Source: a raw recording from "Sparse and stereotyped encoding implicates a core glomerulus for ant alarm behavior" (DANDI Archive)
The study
The authors image odour-evoked calcium responses in the antennal lobe, the brain's first smell centre, of living clonal raider ants (Ooceraea biroi). They ask how alarm pheromones are represented across its glomeruli and how alike this is between individuals. Ants received alarm pheromones, general odorants or paraffin oil (negative control).

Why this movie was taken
It is one of many trials, from the unilateral alarm pheromone set; it was not chosen for what it shows and may be uneventful. A worker 92-99 days into adulthood (ObirOrco-QF2, 15xQUAS-GCaMP6s, ie1-DsRed) received the alarm pheromone 4-methyl-3-heptanone (48%) from 2.3 to 7.3 s. GCaMP6s in olfactory sensory neuron axons brightens as calcium rises. Two-photon imaging of the right antennal lobe; up is lateral, right anterior, though the picture may be rotated or mirrored. Left: fluorescence, dim planes brightened. Right: largest dF/F among the planes against the first two volumes, black 0% or less to white +271%; falls are not shown, and movement or depth drift can cause speckle, patches or bright edges. Each frame is a maximum projection of 8 of 33 planes (35-140 µm deep, 15 µm apart), so depth is lost. 40 frames, about 1.2 s apart, 0-47.18 s; 0.385 µm per pixel. Sideways shifts were corrected; bleaching was not.

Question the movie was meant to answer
Does fluorescence in the antennal lobe change around the odour, and if so where, when and for how long?

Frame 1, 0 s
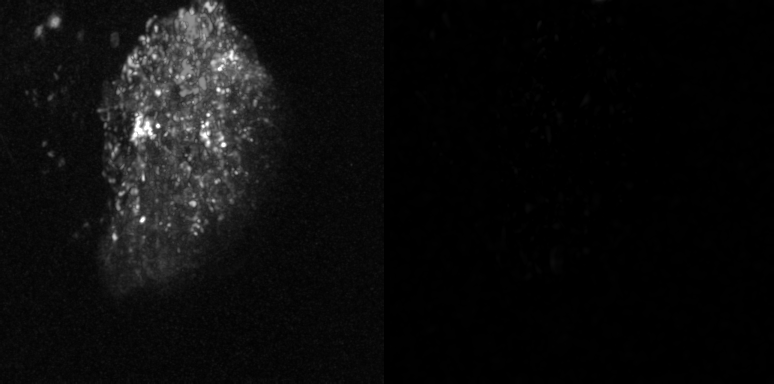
The antennal lobe is waiting at rest, about two seconds before the alarm pheromone arrives. Olfactory sensory neurons in the antenna express odorant receptors together with the co-receptor Orco, and their axons run into this lobe and end in glomeruli. Known work suggests that each glomerulus generally collects axons sharing a receptor, and that clonal raider ants have about 500 of them. When an odorant opens the receptor-Orco channels, the neurons fire, calcium enters their terminals, and they release transmitter onto projection neurons and local interneurons. GCaMP6s, driven here in Orco-expressing neurons, reports that presynaptic calcium, so the signal shows the lobe's input rather than its output.

The experiment asks whether 4-methyl-3-heptanone recruits a few glomeruli or many, and how long their axons stay active.

For now, the sensory axons fill the lobe with a grainy resting signal and several bright clusters. Those clusters probably reflect dense terminals, strong GCaMP6s expression or high resting calcium; a single frame cannot separate these, and overlapping depths hide glomerular borders. The dF/F map is nearly black, with no glomerulus-like patch, but this volume is part of the baseline, so that is expected and does not by itself show the axons are silent.

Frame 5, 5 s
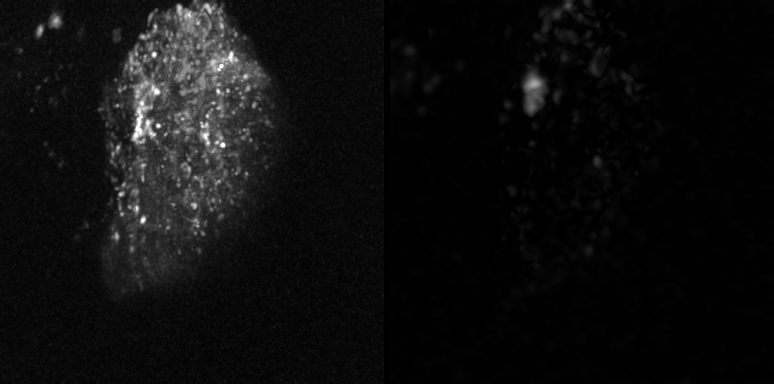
A small group of sensory axons responds to the alarm pheromone. Their terminals take up calcium in one compact patch about 9 by 17 µm, just lateral to the brightest resting cluster near the lobe's edge. That size fits one or two glomeruli, and the patch looks two-lobed, but projecting several depths together prevents a count. Fluorescence there rises by about 100% on average and 175% at its brightest point, and the raw image brightens in the same place. The adjacent resting cluster does not join in; it dims by roughly a tenth and narrows, so a bright baseline does not predict a response. A small depth shift or a fall in its resting calcium could explain that dimming.

The patch is absent at 2 s, barely above the flecks at 4 s and strong at 5 s, so the clear rise lags odour onset by over a second. Probably the odour takes time to reach the antenna, with slow GCaMP6s and volume sampling adding delay.

Weaker flecks, beginning at 2 s mostly along the lateral and anterior edges, are probably movement; a small spot medial and anterior to the patch remains uncertain. Most of the lobe shows no clear rise, so the input so far looks sparse.

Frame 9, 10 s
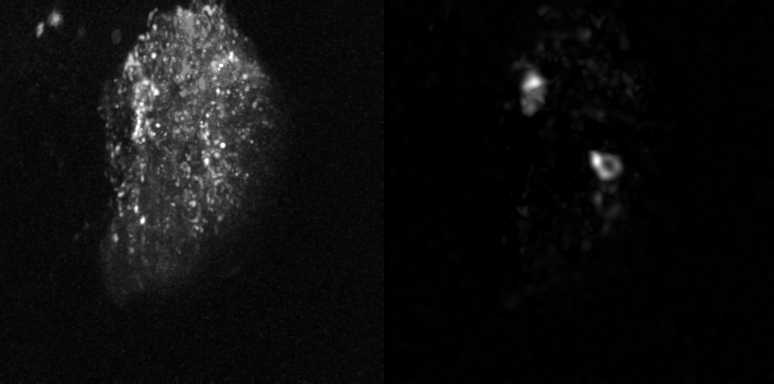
The alarm pheromone now drives a second group of sensory axons, in an area medial and anterior to the first. Their terminals form a ring about 13 µm across, clear at 6 s and stronger by 8 to 10 s, with the raw signal also brighter at its posterior-lateral corner. The small spot I left uncertain at 5 s lies at that corner, so it was probably this response starting. The ring's core and rim have similar resting signal, yet only the rim brightens much, so the dark core is not simply unlabelled tissue. In honeybees and hornets, sensory axons end mainly in a glomerulus's outer rim [PMC4148592, PMC5469875], so the ring may be one glomerulus with a poorly innervated core.

The first patch splits in behaviour: its lateral part strengthens by 7 s while the medial part holds steady, which fits two glomeruli. Both sites remain strong more than 2 s after the odour ended, so firing, lingering odour or slow GCaMP6s decay sustains them. A faint area medial to the ring, at 8 to 10 s, is tentative. Scattered spots that peak at 7 s and fade are probably movement, so input still looks sparse.

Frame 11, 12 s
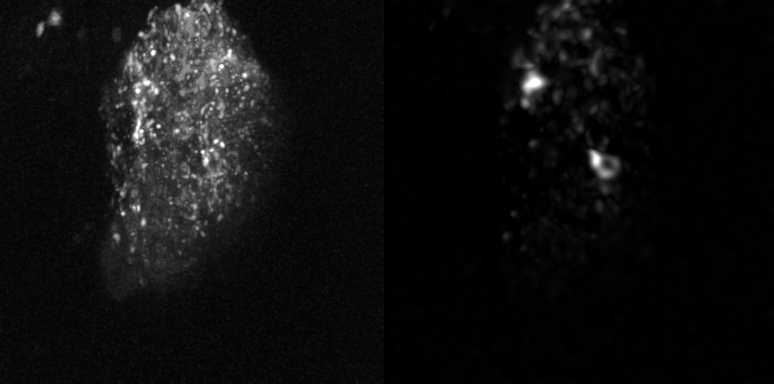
The sensory axons at both main sites still hold raised calcium more than 4 s after the alarm pheromone ended. The ring medial and anterior to the first patch keeps its shape, dark core and brighter posterior-lateral corner; it peaks at about 11 s and has only just begun to dim. Such persistence probably reflects odour still on the antenna or continued firing, since GCaMP6s alone would usually have faded further.

The first patch divides further: its medial part dims by about a quarter from 10 s and loses its medial end by 12 s, while its lateral part stays strong and looks brighter. Different decay rates would fit two glomeruli whose receptors differ in affinity or adaptation. However, weak flecks spread across the lateral half of the lobe over the same interval, bright resting terminals rearrange, and the brightest resting cluster has lost about a quarter of its starting signal. The brain has therefore probably shifted in depth, which could exaggerate both the loss and the gain.

These flecks are not convincing recruitment. The tentative area medial to the ring also weakens to their level, so it remains unconfirmed.

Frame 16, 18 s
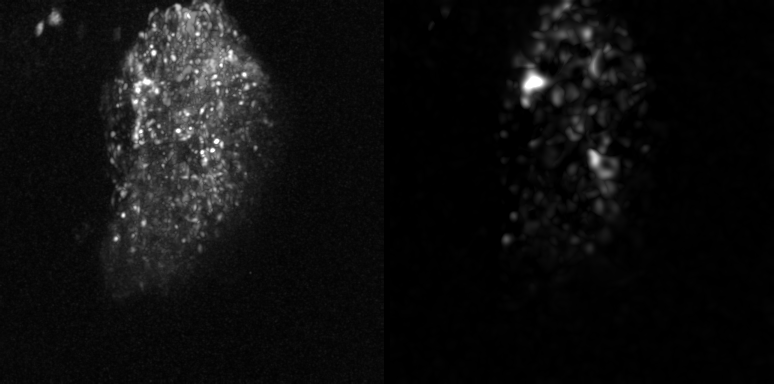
The two main groups of sensory axons now follow different time courses, more than 10 s after the alarm pheromone ended. In the ring, calcium slowly declines: from about 12 s its rim dims all the way round, by roughly a third at 18 s. The core stays dark, the posterior-lateral corner remains brightest, and the lateral side of the rim is now thin. The lateral patch stays near the top of the dF/F scale, with a small spot and a faint glow left where its medial part was.

GCaMP6s alone should decay faster than this, so odour is probably still leaving the antenna or the neurons keep firing. Neurons with a more sensitive or slower-adapting receptor could outlast the others as odour falls. Depth drift remains a rival explanation, because flecks keep spreading across the lobe, resting terminals near the ring rearrange and the once-brightest resting cluster keeps fading. That could erode the ring and sustain the patch.

The area medial to the ring brightens at 17 s, but no more convincingly than the flecks, so I still count no new site.

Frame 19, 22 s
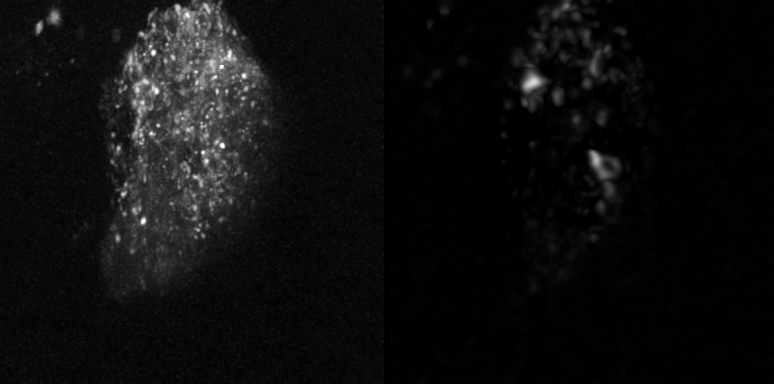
The sensory axons at both main sites still hold raised calcium about 15 s after the alarm pheromone ended, while the ring continues its slow decline. Its rim is dimmer than at 18 s but still closed around the dark core, so the same axons remain active at a lower level. The lateral patch is less steady. At 22 s it drops below the top of the scale, losing about a third of its signal in one volume, as the flecks thin out across much of the lobe and bright resting terminals rearrange together. It had also dipped at 19 s, when the flecks weakened, and recovered at 21 s. Such shared steps suggest that the brain moved in depth and that drift had inflated the lateral patch. The patch's medial part shows only a faint outline and regains no brightness.

The ring steps less with the flecks, so its fall more probably reflects calcium. The area medial to the ring dims along with them and stays unproven. Sustained firing or lingering odour remains likely at both main sites.

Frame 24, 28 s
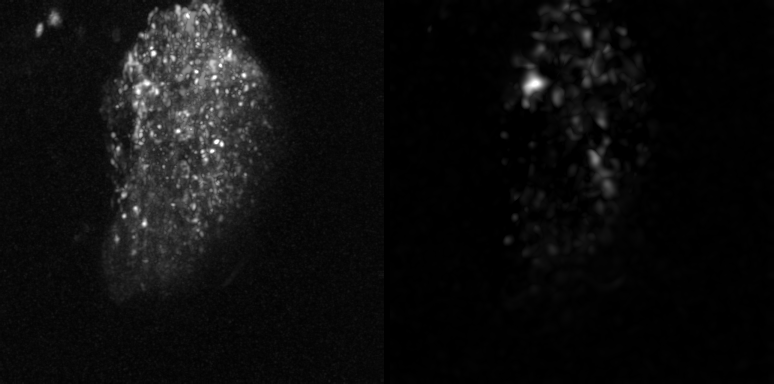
The ring's sensory axons are now probably losing calcium, about 20 s after the alarm pheromone ended, while the lateral patch stays near the top of the dF/F scale. The ring's rim holds to 24 s, dims stepwise from 25 s and is barely traceable around its core by 28 s. Its posterior-lateral corner fades too, to less than half its peak. Flecks return from 23 s, so depth drift contributes, but at 25 s they thin without the ring regaining its 22 s strength; drift alone therefore explains the fall less well.

The lateral patch brightens again as the flecks return, so its rebound is probably movement and not renewed firing. Its persistence could still reflect neurons with a more sensitive receptor responding to residual odour, or slower adaptation.

The area medial to the ring holds steady and now nearly matches the remaining rim. That could be a weak response in a neighbouring glomerulus, but it is no brighter than the strongest flecks, so drift explains it equally well.

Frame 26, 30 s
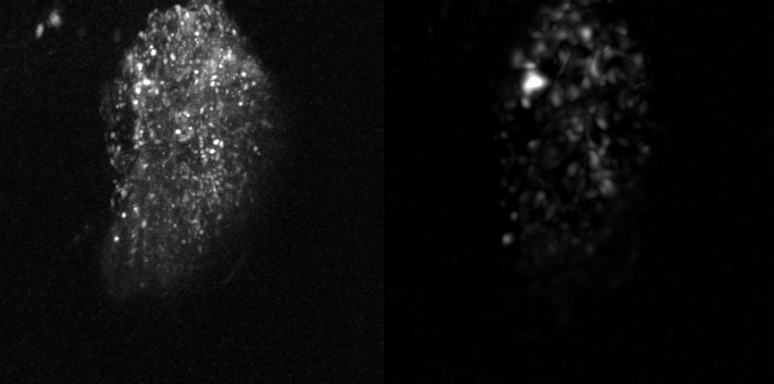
The alarm-responsive sensory axons show no convincing new activity about 23 s after the odour ended; the lobe itself has probably moved in depth again. Weak flecks and thin curved edges multiply through 29 and 30 s, reaching well into the posterior half, while bright resting terminals rearrange in the raw image. A late wave of axon firing across so many glomeruli is less likely, because the fluorescence forms no new compact, glomerulus-sized patch.

The lateral patch grows brighter over the same interval, and small spots beside it strengthen too. The neighbouring cluster, brightest at rest, has meanwhile faded to about half its starting signal, so the tissue in focus there has probably changed, and drift could also have brought other strongly labelled terminals into view. The patch's persistence still fits sustained calcium, but its size no longer measures that calcium reliably.

The ring does not recover clearly among the flecks. The area medial to it keeps its shape and brightness, yet similar spots now surround it, so the case for a weak response there is less secure than at 28 s.

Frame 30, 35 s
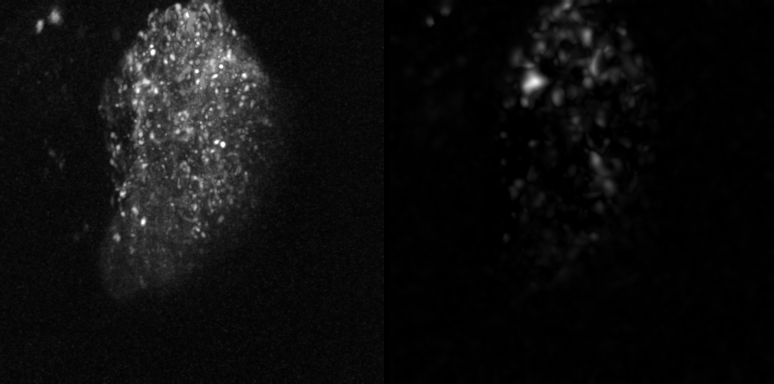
The sensory axons in the lateral patch may be losing calcium, about 26-28 s after the alarm pheromone ended, but movement could produce the same dimming. The patch saturates the dF/F scale through 31 s, then drops below its top at 33 s and stays lower, though still the strongest site. Flecks and a thin line beside the patch at 34 s resemble those at 30 s, which favours some real decline, yet the resting terminals as a whole do not match closely enough to show that the depth was the same. The patch also fell this far at 22 s and recovered. Odour leaving the antenna or receptor adaptation would explain a true fall; bleaching probably adds little, because the lobe's typical resting brightness has hardly changed.

By 35 s flecks thin, especially posteriorly, and resting terminals rearrange, so the depth has probably shifted again. The ring does not re-form, which supports its decay. The area medial to it stays visible, but a curved streak anterior to the lateral patch persists too, so persistence is not proof of a response.

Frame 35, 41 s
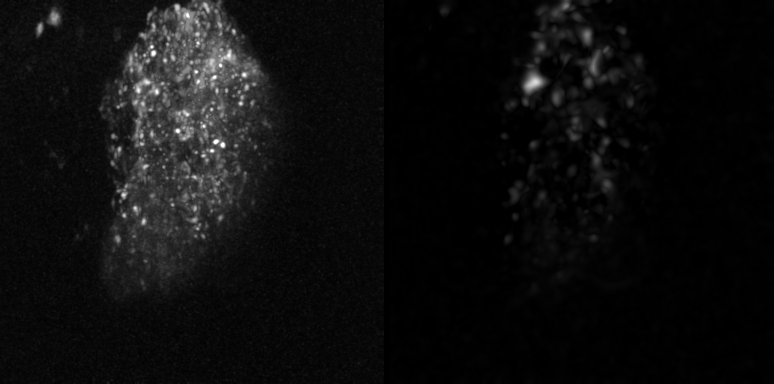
The lateral patch's sensory axons probably still hold raised calcium about 34 s after the alarm pheromone ended, and any decline is slow. The patch dims slightly at 36 s, rebounds at 39 s and dims again by 41 s, remaining the strongest site throughout. Its rebound comes just as several bright resting terminals appear mid-lobe and flecks multiply, so it is probably a depth shift and not renewed firing. Residual odour or slow receptor adaptation could sustain the calcium, but a lasting depth offset from baseline may account for part of the signal.

Small spots cluster near the former ring at 39 to 40 s, without its closed rim or dark core. They arrive with the same rearrangement, so they do not suggest that the ring's axons have reactivated.

The area medial to the ring breaks into separate spots from 39 s and is weaker by 41 s. That could be slow calcium decay, but its change of shape favours drift, leaving a response there unproven.

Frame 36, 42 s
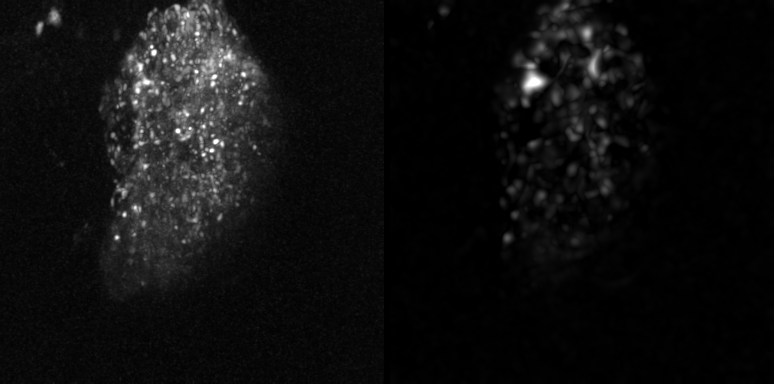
The alarm-responsive sensory axons show no convincing new activity about 35 s after the odour ended; the lobe has most likely shifted in depth again. The lateral patch climbs back to the top of the dF/F scale in one volume, but the curved streak anterior to it brightens too, and so do flecks along the posterior edge and through the medial half. Bright resting terminals rearrange in the raw image, and the edge of a labelled structure outside the lobe also brightens slightly. Movement explains all of these together better than renewed firing in one or two glomeruli.

The patch is now nearly as bright as at 30 s, so its lower level from 33 to 41 s cannot be read simply as calcium decay; depth alone can swing it this much. Its axons may still hold some calcium, but these volumes cannot say how much.

The former ring's site keeps a few small spots without a closed rim, so its axons show no sign of reactivating. The area medial to it remains fragmented among similar flecks, so a response there stays unproven.

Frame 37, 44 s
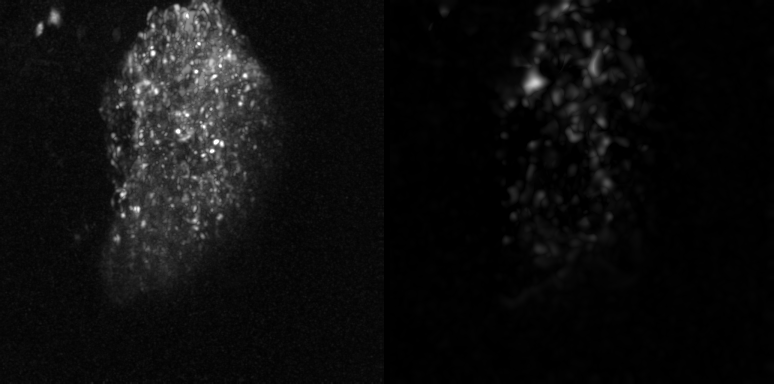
The lateral patch's sensory axons give no sign of renewed firing about 37 s after the alarm pheromone ended. The patch falls back below the top of the dF/F scale and the small spot on its lateral side fades, so its peak at 42 s was brief. The curved streak anterior to it and many flecks along the posterior side dim in the same step, and a faint line appears along the lobe's medial border. That points again to a small movement of the brain more than to a sudden drop in calcium.

The patch nevertheless keeps its position and compact shape and is still the strongest site. Its axons may therefore retain some calcium, through residual odour or slow receptor adaptation, although a lasting depth offset could leave a similar signal.

The former ring's site keeps only a small curved spot, much as at 42 s, without a closed rim. The area medial to it also remains broken into spots like those around it, so neither shows new axon activity.

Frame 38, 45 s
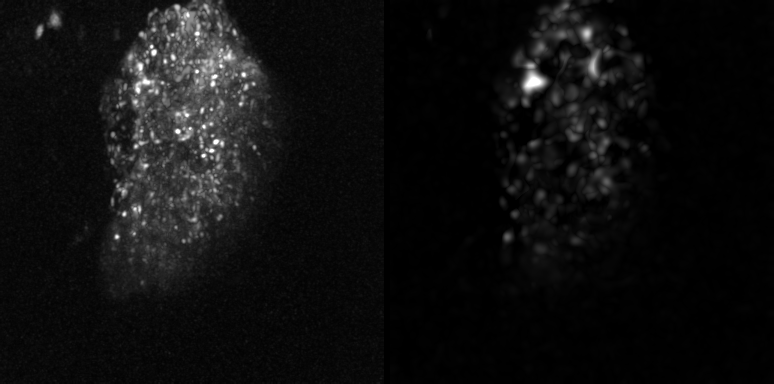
The sensory axons of the lateral patch show another apparent rise about 38 s after the alarm pheromone ended, but the brain has probably moved back toward its 42 s depth. The patch returns to the top of the dF/F scale in one volume, and the small spot on its lateral side reappears with it. The curved streak anterior to the patch and flecks across much of the lobe, including its posterior edge, strengthen in the same step, while the faint line along the medial border fades. Resting terminals beside the patch also look brighter in the raw image. Renewed firing in one glomerulus would not explain such widespread changes.

The patch's down-and-up swing since 42 s therefore says little about calcium decay, though its fixed position still allows some lasting calcium.

The former ring's site keeps its curved spot with others beside it, but no closed rim. The area medial to it fills in slightly along with the flecks, so a response there remains unproven.

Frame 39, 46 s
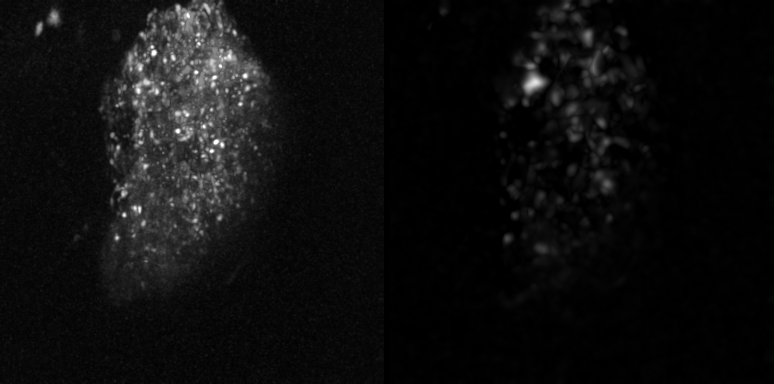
The lateral patch's sensory axons probably have not changed their firing much, about 39 s after the alarm pheromone ended; the lobe seems to have slipped back toward its 44 s depth. The patch again drops below the top of the dF/F scale while keeping its shape and position. The spot on its lateral side, the curved streak anterior to it and many posterior flecks dim in the same step, and a faint line returns along the lobe's medial border. Such a quick, repeated reversal fits brain movement, perhaps from muscle or gut activity, better than bursts of firing in one glomerulus.

Because the patch remains the strongest site at both apparent depths, some lasting calcium in its axons is plausible, though a depth offset from baseline could still contribute.

The former ring's site keeps its curved spot without a closed rim. Medial to it, one compact spot holds while its neighbours fade, which slightly favours a weak response there but does not prove it.

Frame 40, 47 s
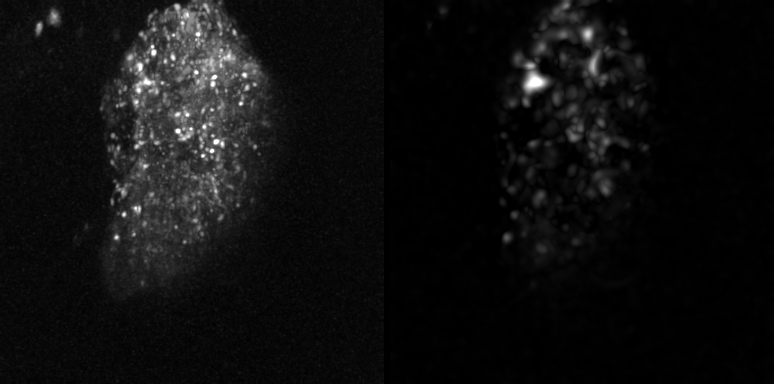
The lateral patch's sensory axons end the recording with their signal still high, about 40 s after the alarm pheromone ended, but this last rise is probably movement. The patch returns to the top of the dF/F scale as the spot on its lateral side and the anterior curved streak brighten and the medial border line fades, repeating the swings to 42 and 45 s. The lobe therefore seems to move between two depths. Lasting calcium remains plausible, but its amount and endpoint are unknown.

The former ring's site shows a few clustered spots without a closed rim, so its axons do not reactivate. The area medial to it brightens slightly along with the flecks and stays unproven. The cluster that was brightest at rest has sunk to less than half its starting signal, so the tissue in view no longer matches the baseline.

Overall, this trial supports sparse input: the lateral patch and the ring, probably two or three glomeruli, responded within seconds of odour onset and outlasted it. The ring peaked near 11 s, declined gradually and had lost half its signal by about 25 s, whereas the patch never clearly returned to baseline.

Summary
Olfactory sensory neurons carry odour information from the antenna to antennal lobe glomeruli, where incoming spikes admit calcium into axon terminals and trigger transmitter release. GCaMP6s reports this presynaptic calcium, so the movie shows the lobe's input. Before the alarm pheromone, the axons had only their resting, clustered signal. By 5 s, terminals in a compact lateral patch about 9 by 17 µm had brightened strongly; by 6 s, a 13 µm ring medial and anterior to it had too. Both outlasted the odour's end at 7.3 s. The patch lost its medial end at 12 s as the lobe apparently moved in depth. The ring peaked near 11 s, declined gradually, kept its closed rim beyond 22 s, and was barely traceable by 28 s. The lateral patch stayed strongest to 47 s, but its swings, shared with flecks across the lobe, probably reflect movement. The cluster brightest at rest never responded and faded throughout. Lingering odour, continued firing or slow receptor adaptation could explain lasting calcium.

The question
Partly answered. Fluorescence rises around the odour in two compact places, probably two or three glomeruli: the lateral patch by 5 s and the ring from 6 s, strongest at about 10-11 s. Their onset, before the widespread flecks, is the best evidence for odour-driven calcium. A second trial of this odour in the same ant lit the same two sites at similar times, while a 4-methyl-3-hexanol trial lit the ring's site without a comparable lateral patch; no paraffin oil trial was compared. The ring lost half its signal by about 25 s, some 18 s after the odour ended. The patch's duration is unresolved: it is still bright at 47 s, but it rises and falls in step with surrounding flecks. Depth movement and projection leave weaker responses unproven, including the area medial to the ring, which showed almost no rise in the repeat trial. Bleaching looks small, and decreases are not displayed in the dF/F map.

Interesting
1. The ring had a dark core from 6 s to about 25 s, although core and rim had similar resting signal, and a ring appeared at this site in both other trials of this ant. Sensory axons may fill mainly one glomerulus's rim, as in honeybees and hornets [PMC4148592, PMC5469875]; neighbouring small glomeruli could look similar. Confidence is moderate. Finer depth sampling, followed by synaptic and axonal staining of the same lobe, would test this.

2. The ring faded while the lateral patch persisted, as also happened in the repeat trial. Their neurons may differ in receptor sensitivity or adaptation, so the active set could change as odour clears. In the hexanol trial the patch's site stayed much dimmer despite similar late flecks, which makes movement alone less likely. Confidence is low to moderate, because starting depth differed and an offset could still sustain the patch. Repeated trials with a calcium-insensitive reference label, measured odour clearance and several concentrations would separate these.

3. The brightest resting cluster dimmed by about a tenth at 5 s beside a strongly responding patch, and to less than half by the end. It also began bright and dimmed in both other trials of this ant, while typical lobe brightness barely changed, so simple bleaching is unlikely. Depth movement could remove it from view, or its resting calcium could fall. Confidence is high that it did not brighten, low for the cause. A reference fluorophore in the same axons and unstimulated recordings would test it.

